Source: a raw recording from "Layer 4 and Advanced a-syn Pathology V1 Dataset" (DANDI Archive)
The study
Alpha-synuclein preformed fibrils, which seed Lewy-like aggregates, were injected into mouse primary visual cortex (V1), and neuronal calcium was imaged there in vivo, in layer 4 at 3-6 months and in Thy1-jRGECO1a mice at an advanced stage (11-13 months).

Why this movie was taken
It is one of the spontaneous activity runs; other runs used visual stimulation. Live mouse 1167 (Thy1-jRGECO1a) is filmed by two-photon in V1, 12 months after injection; the file does not say whether it received fibrils or was a control. jRGECO1a is a red calcium indicator in excitatory neurons that brightens when they fire; it does not label aggregates. Left: fluorescence at fixed contrast. Right: rise above each pixel's own baseline (30th percentile of the clip), black 0% to white +29%; fine speckle is noise and embossed edges are tissue motion. The clip is a 59.6 s excerpt (raw frames 2105-2704 of 3000, 10 Hz), four averaged per frame, 0.4 s apart, rigidly aligned and smoothed in time and space, so brief or faint events may be blurred. Bleaching is uncorrected. Scale is not recorded; the view may be rotated or mirrored.

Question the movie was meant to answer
Is there spontaneous calcium activity in this field, and if so where, when and how strong?

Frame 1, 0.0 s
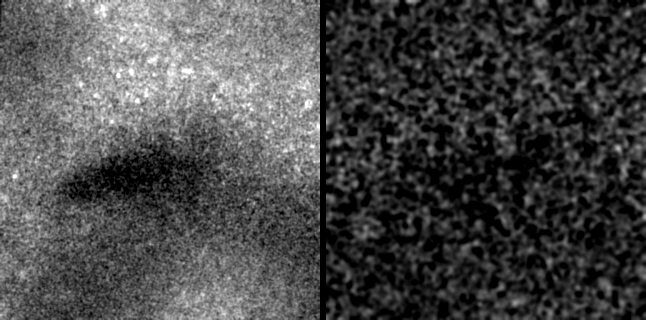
Excitatory neurons of the visual cortex fill this field, carrying jRGECO1a in their cell bodies, dendrites and axons. When such a neuron fires, voltage-gated channels admit calcium, the indicator binds it and brightens within tens of milliseconds, and fluorescence then falls as pumps and buffers clear the ion; in V1 neurons of these Thy1 mouse lines the half-decay was only about 0.11-0.18 s (PMC6181368). Without visual stimulation, activity comes from recurrent cortical input, thalamic drive and brain state, from arousal to anaesthesia; the file does not say whether this mouse was awake. The experiment asks how much of that activity remains 12 months after injection, though the treatment is unknown and aggregates are not visible here.

The tissue shows mostly diffuse neuropil with scattered small bright puncta and few recognisable cell bodies. The puncta may be processes cut in cross-section, jRGECO1a accumulated in lysosomes, as reported in these lines (PMC6181368), or lipofuscin in ageing neurons. The elongated dark zone is probably the shadow of a blood vessel, whose blood absorbs light, so neurons beneath it would be hard to read.

The clip opens with only speckle in the baseline-relative signal and no soma- or dendrite-shaped rise. Weak or brief firing could still be hidden in that noise.

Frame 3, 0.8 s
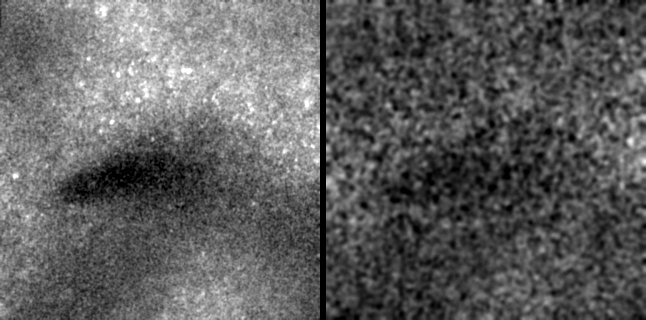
The neuropil probably becomes more active together here: the jRGECO1a signal rises across most of the field by 0.4 s and climbs further to a peak at 0.8 s, about 5% above the opening level, with no single soma or dendrite standing out. A shared rise like this fits many axons and dendrites receiving synchronous input, each admitting a little calcium. In mouse V1 such neuropil fluctuations are coherent over at least 200 micrometres and stronger under light anaesthesia than in quiet wakefulness (PMC5519560), so brain state, which is not recorded here, matters. The rise is strongest in the puncta-rich tissue at the margin beyond one end of the vessel shadow, followed by the tissue near the opposite tip and on the shadow's far side, and is weakest within the shadow, where little neuronal light reaches the detector.

Brain movement remains an alternative. The opening frame is noisier than the next ones, so puncta that seem to appear or fade between them are poor evidence of a focus change; between 0.4 and 0.8 s the puncta keep their contrast while the signal still climbs, which favours calcium. A decay over the next second or so, with the puncta stable, would strengthen that reading.

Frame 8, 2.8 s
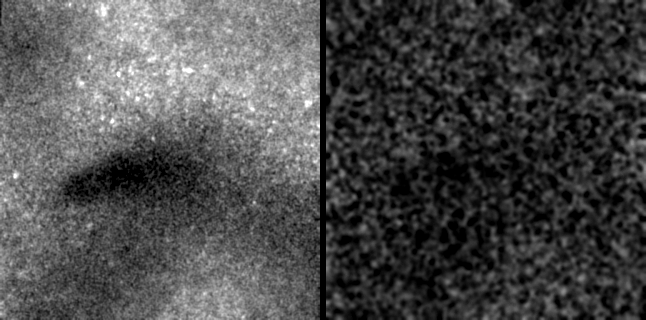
The neuropil's shared rise fades over about two seconds here, as expected if synchronous input wanes and pumps clear calcium from many fine axons and dendrites. The jRGECO1a signal falls steadily across most of the field from 0.8 to 2.8 s. The exception is the margin beyond the vessel shadow, which recovers by about 2% at 2.0 s while the far side barely changes and the tissue near the opposite tip goes on falling. That local rebound suggests a second, weaker input reaching mainly the margin, although tilt of the tissue cannot be excluded. Indicator decay alone would be faster than this, so activity probably tapers rather than stopping at once.

Within the margin a small spot, seen at 0.8 and 1.2 s, is bright again at 2.4 s and nearly gone by 2.8 s. A bouton or dendrite firing repeatedly could do this, but so could a punctum moving in and out of focus.

The puncta as a group keep their contrast through the decline, which favours calcium over a change of depth, although the tissue slides slightly sideways after 2.0 s. No cell body shows a distinct transient.

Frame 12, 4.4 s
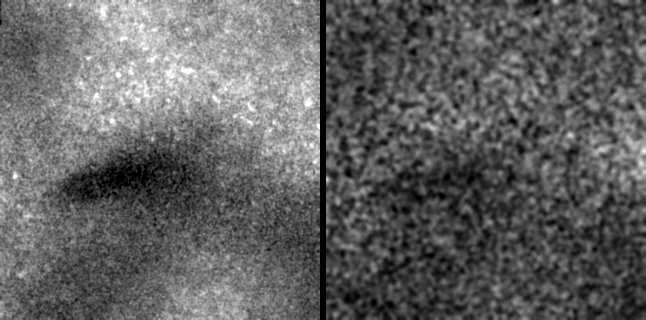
The neuropil is quiet for about a second and then probably enters a second bout of shared activity. The jRGECO1a signal stays low through 3.6 s, rises across most of the field at 4.0 s and reaches its peak at 4.4 s, 5-6% above the preceding level. Because neighbouring moments are blended, a single burst shorter than half a second would also appear as a half-height step followed by a peak, so the two steps need not mean that calcium is building up.

The rise is strongest in the tissue at the margin beyond the vessel shadow, about 8%, and clear in the puncta-rich neuropil beside it, but only about half as large on the shadow's far side. It is diffuse, without the outline of a soma or dendrite. Local processes there may share a strong input, or the same patch may brighten whenever the brain shifts.

Movement is a real concern for this bout: the puncta lose about a tenth of their contrast between 3.2 and 4.4 s, and the tissue slides slightly back toward its earlier position. Defocus alone should dim rather than brighten the neuropil, so calcium still probably contributes. Arousal or body movement could drive both, but behaviour is not shown.

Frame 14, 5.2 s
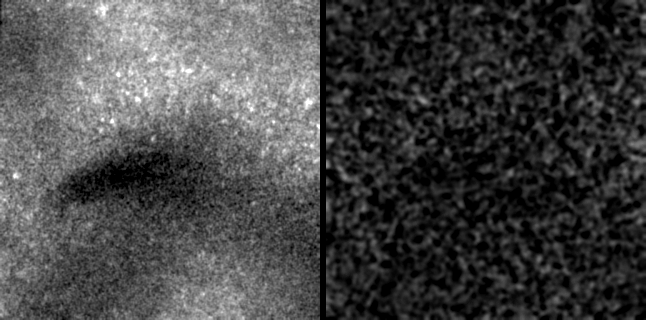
The second shared bout ends here: the neuropil's calcium probably falls as synchronous input stops and pumps clear the fine axons and dendrites. The jRGECO1a signal drops across the field by 4.8 s and is near baseline by 5.2 s, without the rebound seen after the first bout. This 0.8 s fall is as fast as the blended sampling can show, so the input could have lasted less than half a second.

The tissue at the margin beyond the vessel shadow keeps the clearest residue at 4.8 s, then fades too. Having risen highest, it would take longest to reach baseline; extra local firing is not needed.

The puncta, which dimmed as the signal peaked, regain part of their contrast as it falls. The tissue therefore probably shifted in depth during this bout and partly returned, and displacement cannot be separated cleanly from calcium here. No soma or dendrite shows its own transient.

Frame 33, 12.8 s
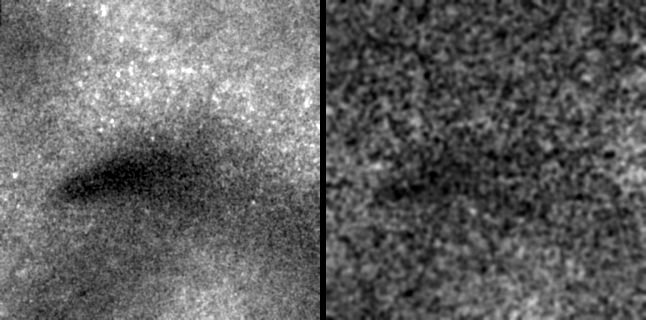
The neuropil shows a string of small shared rises and then a much larger third bout, as recurrent, thalamic or state-related input repeatedly drives many axons and dendrites to admit a little calcium. The jRGECO1a signal lifts by roughly 2-3.5% at 6.0, 8.0, 9.2 and 11.2 s, falling back between, then climbs from 12.4 s to about 7% above its preceding level at 12.8 s. The tissue is therefore not silent between the larger bouts: weak events recur every one to two seconds, with amplitude varying more than timing.

In most of the small rises the margin beyond the vessel shadow and the neuropil on the shadow's far side respond most. At 12.8 s both rise by about a tenth, joined by tissue near the opposite tip, while the shadow and the puncta-rich neuropil rise less. An illumination change would lift all tissue by the same fraction, so this unevenness argues against it.

The puncta keep nearly the same contrast at 12.8 s as at 12.0 s and in earlier quiet moments, so calcium explains this rise better than focus drift, though small axial movement remains possible. No soma or dendrite stands out, so the activity cannot be assigned to individual neurons.

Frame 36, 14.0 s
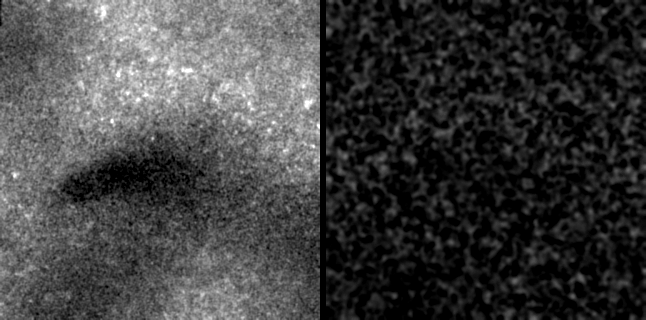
The third shared bout peaks and ends here: the neuropil's synchronous input probably stops after about 13.2 s, and pumps and buffers then clear calcium from many axons and dendrites together. The jRGECO1a signal peaks at 13.2 s, roughly 8% above its preceding level, having been nearly as high at 12.8 s, so this input lasted longer than the second bout's, probably most of a second. It drops across the field by 13.6 s and is near baseline by 14.0 s, as fast as after the second bout.

The margin beyond the vessel shadow and the neuropil on the far side respond about equally, by 11-12%. At 13.2 s the brightest part of the margin looks like a compact, rounded patch, and a second such patch lies on the far side; both weaken by 13.6 s and are gone by 14.0 s. They could be clusters of processes firing more strongly than their surroundings, but the margin patch is cut off by the field edge and neither has a soma's outline.

The puncta keep their positions and almost all their contrast through the peak and fall, so this bout is good evidence for calcium rather than movement.

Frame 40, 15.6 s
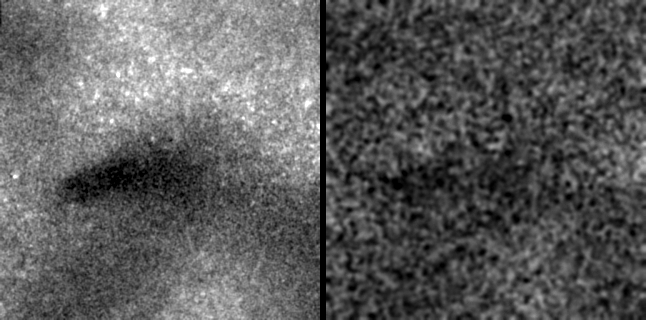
The neuropil stays quiet for just under a second, then probably enters a fourth shared bout, with synchronous input again driving many axons and dendrites to admit calcium. The jRGECO1a signal is lowest at 14.4 s and still low at 14.8 s. It then rises across most of the field at 15.2 s and peaks at 15.6 s, about 7% above the preceding level, with the half-step and peak expected of one brief burst. It comes 2.4 s after the previous peak, close to the spacing of the smaller rises before it, as slow network fluctuations could produce.

The neuropil on the shadow's far side rises most, about 9%, with the margin beyond the shadow close behind at 8% and the shadow itself among the least.

The puncta keep their contrast from 14.4 through 15.6 s, so calcium best explains the whole rise. Faint thin processes, perhaps dendrites, become visible at 15.6 s; a slight local change of depth could reveal them, but the field as a whole does not defocus. No soma shows its own transient.

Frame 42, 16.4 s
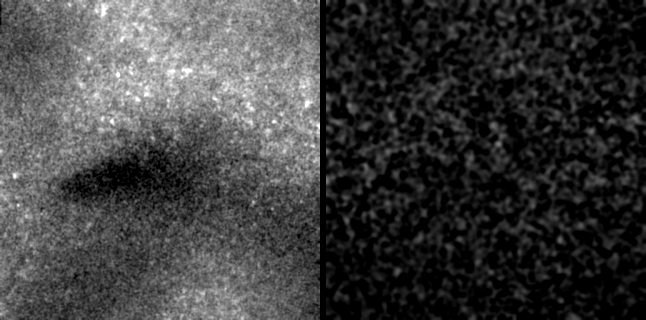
The fourth shared bout ends here: synchronous input to the neuropil probably stops after about 15.6 s, and pumps and buffers clear calcium from many axons and dendrites together. The jRGECO1a signal drops across the field by 16.0 s and is near baseline by 16.4 s, the same roughly 0.8 s fall as in the second and third bouts, which the blended sampling largely sets. At 16.0 s the margin and the puncta-rich neuropil beside the shadow keep slightly more signal than the far side, which had risen most and therefore falls fastest.

The puncta as a group keep their contrast from 15.6 to 16.4 s while the signal falls by about 6%, so calcium clearance explains the decline and no general return of focus is needed. The faint thin processes fade over the same interval. One is visible in the rise signal until 16.0 s; it could be a dendrite holding calcium, but a process briefly in focus is at least as likely.

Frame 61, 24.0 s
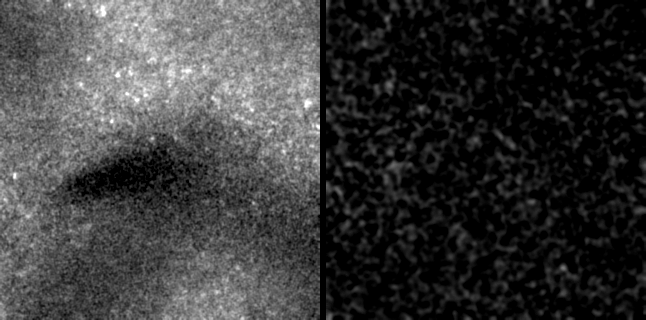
The neuropil returns to mostly low activity after the fourth bout, with three weaker shared rises that probably reflect brief or partial synchronous input to many axons and dendrites. The jRGECO1a signal lifts by about 3% around 17.6 s and again around 21.2-21.6 s, and by about 2% at 23.2 s, each time sinking back within roughly a second, and is lowest at 20.0 s.

The neuropil on the far side of the vessel shadow responds most in all three, reaching about 7% at 17.6 s when the margin gains under 3%. If this is calcium, the input does not always favour the same tissue. That side has few puncta, however, so movement is hard to check there; elsewhere the puncta change contrast by only a few percent.

A short, thin streak beside the shadow at 24.0 s could be an active dendrite, but it is no stronger than the speckle at the same place at other times and the tissue is shifting sideways then, so it is not counted as activity. No soma shows a clear transient.

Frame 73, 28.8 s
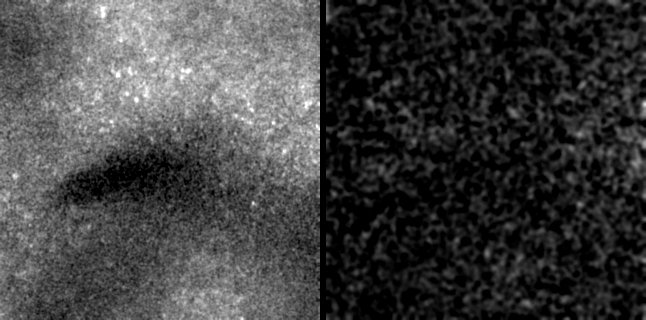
The neuropil shows a weak shared rise, then dims below its earlier level and begins to brighten again. The jRGECO1a signal is very low at 24.8 s, climbs slowly to about 3% above that at 26.8 s, and drops by 28.0-28.4 s to the lowest level so far. The neuropil on the far side of the vessel shadow leads the rise, as at 17.6 s. Modest synchronous input to many axons and dendrites could do this.

Focus is a strong alternative here. The puncta sharpen by about a tenth between 24.8 and 26.4 s and dim by as much by 27.6-28.0 s, in step with the neuropil. The rise and the dip may therefore be tissue moving through the focal plane, and this episode is weaker evidence for calcium than the larger bouts.

By 28.8 s the signal is up again, now strongest at the margin beyond the shadow. The favoured tissue thus switches between episodes, as different inputs or tissue tilting through focus could cause. The streak seen at 24.0 s is gone by 24.8 s, and no soma stands out.

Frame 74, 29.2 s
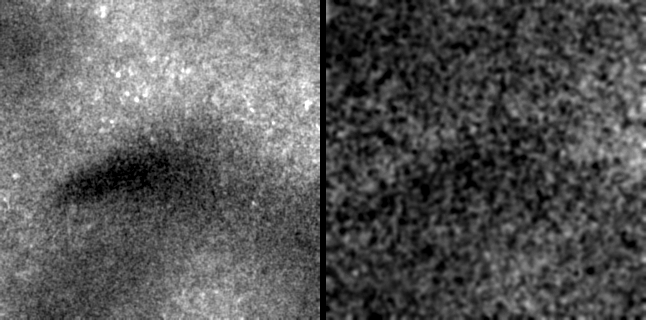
The neuropil probably enters another strong shared bout here, as synchronous input recruits many axons and dendrites at once. The jRGECO1a signal, already half risen at 28.8 s, peaks across most of the field at 29.2 s, roughly 10% above the dip at 28.4 s and 7-8% above the earlier floor. The two steps again fit one brief burst. The margin beyond the vessel shadow rises most, now as a broad, diffuse patch rather than a few spots, with the neuropil on the far side close behind; the shadow and the tissue beyond its opposite end rise least. The same two regions dominated the third and fourth bouts.

Movement probably contributes: the fine texture of the tissue changes more around this onset than at any earlier moment, and the puncta lose some contrast, while faint thin processes appear near the shadow's opposite tip. Because defocus alone should dim structures rather than brighten the neuropil, a calcium rise remains the simpler account of the peak. Arousal or body movement could drive both. No soma stands out.

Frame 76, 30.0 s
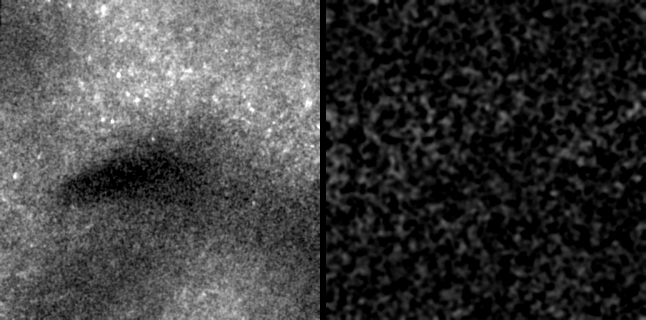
The strong bout ends here: synchronous input to the neuropil probably stops soon after 29.2 s, and pumps and buffers clear calcium from many axons and dendrites together. The jRGECO1a signal falls across the field by 29.6 s, with the margin beyond the vessel shadow keeping the most, and settles about 2% above the earlier floor by 30.0 s. This again takes about 0.8 s, as after the earlier strong bouts, though temporal smoothing largely sets that apparent time, so it is not a clean measure of clearance.

The puncta, dimmed at the peak, regain about a tenth of their contrast by 30.0 s, the processes near the shadow's tip fade, and the shadow looks darker and broader. A return of focal depth therefore accompanies the fall and may add to it, so this decline is weaker evidence for calcium than those after the third and fourth bouts. Vessel dilation is possible, but 0.4 s is abrupt for it. No soma stands out.

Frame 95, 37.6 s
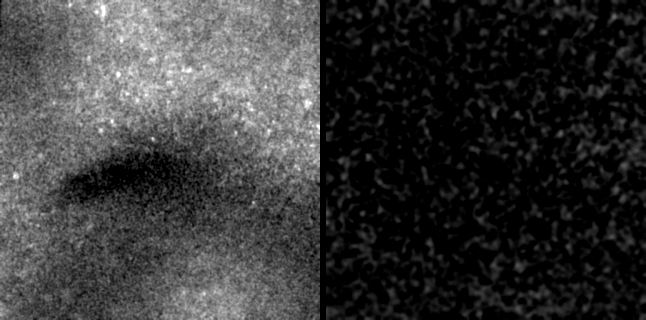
The network is mostly quiet after the strong bout, with three small shared lifts and no large synchronous event. The jRGECO1a signal rises by about 2-3% around 31.6, 33.2 and 36.4 s, sinks between, and is very low by 37.6 s. The lifts at 33.2 and 36.4 s rise and fall with the sharpness of the puncta, which also dim clearly at 34.0-34.4 s, so tissue passing through focus may explain much of them. The lift at 31.6 s comes without sharper puncta and could be a small calcium rise. A slow fall in the floor, probably bleaching, also lowers the signal by about 4% from the start.

One local change stands out: a compact, rounded spot in the puncta-rich neuropil beside the vessel shadow is raised from 30.4 to 31.6 s, 7-9% above its surroundings, is gone by 32.4 s and returns more weakly at 35.2-36.4 s. A dendrite or small group of processes firing for about a second could do this, which would be the first clear localised activity away from the field's edges. However, a bright punctum and a thin curved process become sharper there at the same time, so a structure moving into focus is equally plausible, and no soma outline is visible.

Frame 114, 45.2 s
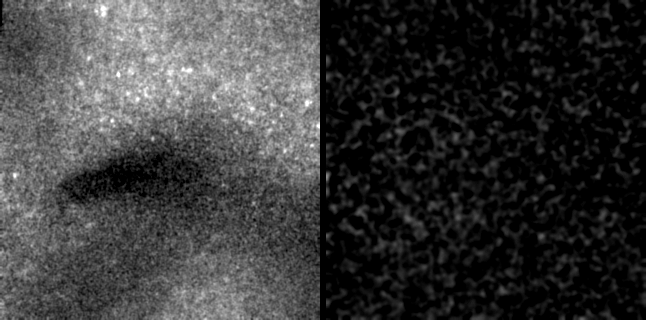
The neuropil stays quiet for several seconds, then probably enters another shared bout, as synchronous input again drives calcium into many axons and dendrites at once. The jRGECO1a signal is very low from 38.0 to 40.4 s, lifts by about 2% at 41.2 s, then rises across the whole field at 42.4 s to a peak of about 5-6% at 42.8 s. By 43.6 s it is gone, a rise and fall as brief as in the earlier strong bouts, and at 44.0 s it is the lowest so far. A weak lift follows by 45.2 s.

The neuropil on the far side of the vessel shadow and the margin beyond it again rise most, about 8%, and the shadow and the dim tissue near its opposite end about half as much. That unevenness argues against a simple change in illumination, which would also have brightened the puncta in proportion; instead they lose nearly a tenth of their contrast. Some shift in depth therefore accompanies this bout, though defocus alone should not brighten the neuropil. No soma or dendrite stands out, and the spot seen at 31.2 s does not clearly return.

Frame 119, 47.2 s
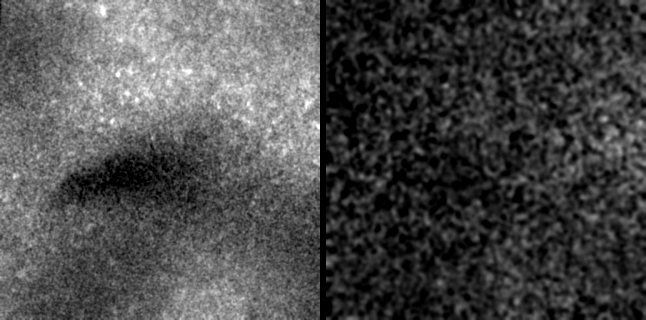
The neuropil stays quiet for just over a second apart from a slight lift at 45.6 s, then probably begins another strong shared bout, as synchronous input drives calcium into many axons and dendrites. The jRGECO1a signal remains near speckle level through 46.4 s, rises at 46.8 s and peaks at 47.2 s, 4-6% above the preceding level.

The margin beyond the vessel shadow leads again, gaining about 7%, as a diffuse patch with a few brighter spots. This onset is not uniform: by 46.8 s the margin and the far side have completed about four-fifths of their rise, whereas the puncta-rich neuropil and the tissue at the shadow's opposite tip have completed just over half. Activity spreading from the margin would look like this, but at 0.4 s per sample the lag cannot be measured, and tilt could imitate it.

The main puncta persist with only a small loss of contrast, favouring calcium, although an isolated punctum near the shadow's tip fades, so slight local focus drift may contribute. One spot at the margin is raised from 46.4 to 47.2 s, a little before the shared rise, and could be an active process, but it barely exceeds the noise and no soma is resolved.

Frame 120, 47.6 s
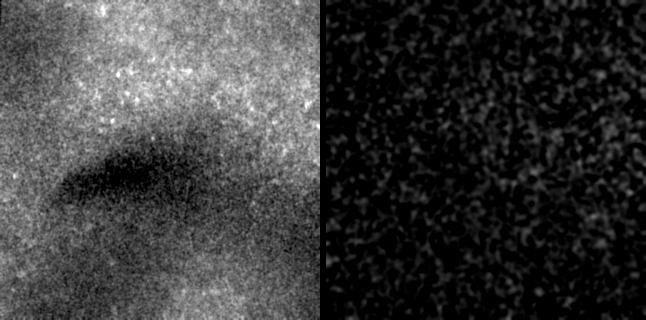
The strong bout is already ending: synchronous input to the neuropil probably stops around 47.2 s, and pumps and buffers begin clearing calcium from many axons and dendrites together. The jRGECO1a signal drops by about 4% across the whole field within 0.4 s, most of the way to baseline. The margin beyond the vessel shadow keeps a weak, diffuse residue, as expected where the rise was largest. Such an abrupt fall needs an indicator and calcium clearance quicker than the sampling, which fits jRGECO1a.

The bright spot at that margin fades along with its surroundings, so by itself it gives no evidence of a process firing independently.

The main cluster of puncta keeps its position and contrast during the fall, and the isolated punctum near the shadow's tip stays dim. No return of focus therefore coincides with the drop, which favours calcium. No soma or dendrite stands out.

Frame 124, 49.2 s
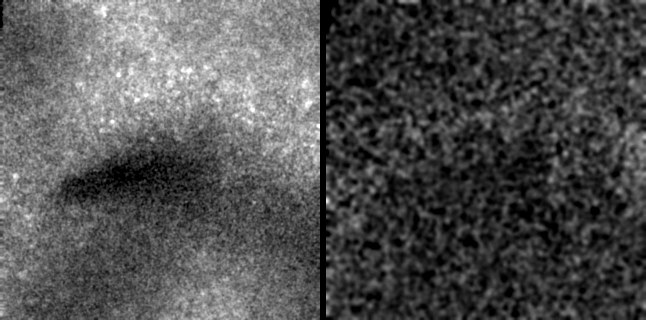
The strong bout finishes, the neuropil is quiet for under a second, and then synchronous input probably drives calcium into many axons and dendrites again. The jRGECO1a signal is almost absent at 48.0 and 48.4 s, rises across the field at 48.8 s and peaks at 49.2 s, 7-8% above the preceding low. With the late floor taken into account, this bout is as strong as the largest earlier ones. It peaks 2 s after the previous one, a spacing also seen among earlier peaks, so network input may fluctuate at about this pace without being regular.

This rise is more even than most: the margin beyond the vessel shadow and the tissue at the opposite tip gain about equally, and the rest of the field, including the shadow, gains only somewhat less. The tissue moves by a barely detectable amount and the puncta as a group keep their contrast from 48.0 to 49.2 s, favouring calcium, although the isolated punctum near the tip brightens, so a slight local depth change is possible.

A faint, curved streak near the margin persists from 48.0 to 48.4 s. It could be a dendrite holding calcium, but it barely exceeds the speckle, and temporal smoothing can carry noise between frames. No soma stands out.

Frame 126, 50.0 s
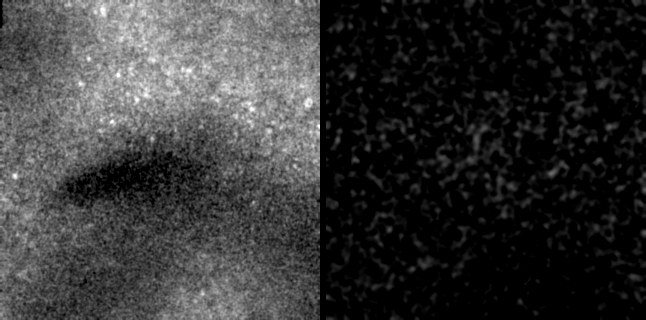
The second bout of this close pair ends here: synchronous input to the neuropil probably stops around 49.2 s, and pumps and buffers then clear calcium from many axons and dendrites together. The jRGECO1a signal drops across the field by 49.6 s and is almost gone by 50.0 s, the same time course as after the earlier strong bouts. At 49.6 s the margin beyond the vessel shadow, the puncta-rich neuropil and the tissue near the opposite tip keep similar residues, while the far side has already fallen further and is quietest at 50.0 s.

The main puncta keep their positions. The isolated one near the shadow's tip is brighter, but as a group the puncta lose several percent of their contrast as the signal falls. The tissue is therefore tilting or moving slightly in depth, which may add to the fall, most plausibly on the far side.

A tiny spot at the shadow's edge toward the margin stays faintly raised from 49.2 to 50.0 s while its surroundings fall. It could be a process holding calcium, but it is close to speckle level and smoothing can carry noise between frames. No soma stands out.

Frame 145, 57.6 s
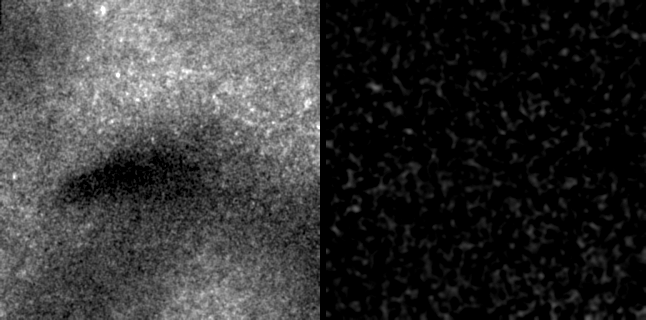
The neuropil probably stays mostly quiet after the paired strong bouts, apart from one weak, slow episode. The jRGECO1a signal is low at 50.8 s, climbs gradually by about 3% to 52.8 s and is back down by 53.6 s. That slow climb differs from the abrupt strong bouts. The far side and the tissue toward the shadow's opposite tip gain slightly more than the margin.

Modest synchronous input could let a little calcium into many axons and dendrites, but focus is at least as good an explanation. The puncta sharpen by about a tenth between 50.8 and 52.0 s and dim again by 53.2 s, so the neuropil brightens and darkens roughly as the tissue passes through the focal plane. This episode is therefore not counted as firm activity.

The far side lifts very faintly between 55 and 57 s, barely above speckle, and the field is near baseline at 57.6 s while the puncta hold steady. No soma or dendrite shows a clear transient, and uncorrected bleaching makes weak late activity look smaller still.

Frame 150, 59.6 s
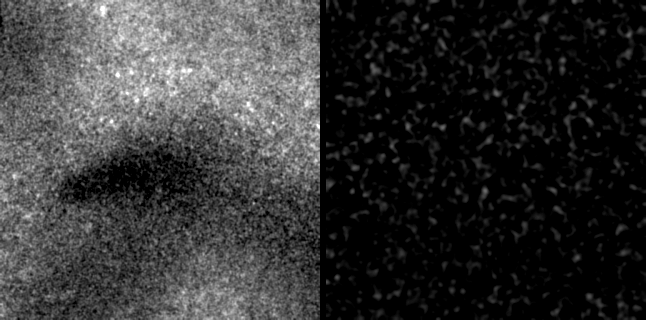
The neuropil stays quiet to the end of the clip, with no sign of the broad synchronous input behind the earlier bouts. The jRGECO1a signal lifts by about 1-2% around 58.4 s, slightly more on the far side of the vessel shadow, and sinks back by 59.2 s. This could be a little shared calcium entry, but it is too small to count as activity. The puncta as a group keep their contrast.

Over the minute, this field probably shows spontaneous activity as irregular, brief neuropil bouts. The clearest raise the field average by roughly 5-8%, each typically lasting a second or less, and many smaller lifts of 2-4% fall between them, often about two seconds apart. The margin beyond the shadow and the far side usually respond most. The strong bouts do not consistently follow puncta sharpness, and those at 13.2 and 15.6 s come without a detectable focus change, whereas several weak lifts after about 24 s follow it and may be movement. No soma or dendrite gave a convincing transient of its own, so single-neuron firing is unresolved rather than absent, and with treatment unknown, neither the bouts nor the quietness can be attributed to alpha-synuclein.

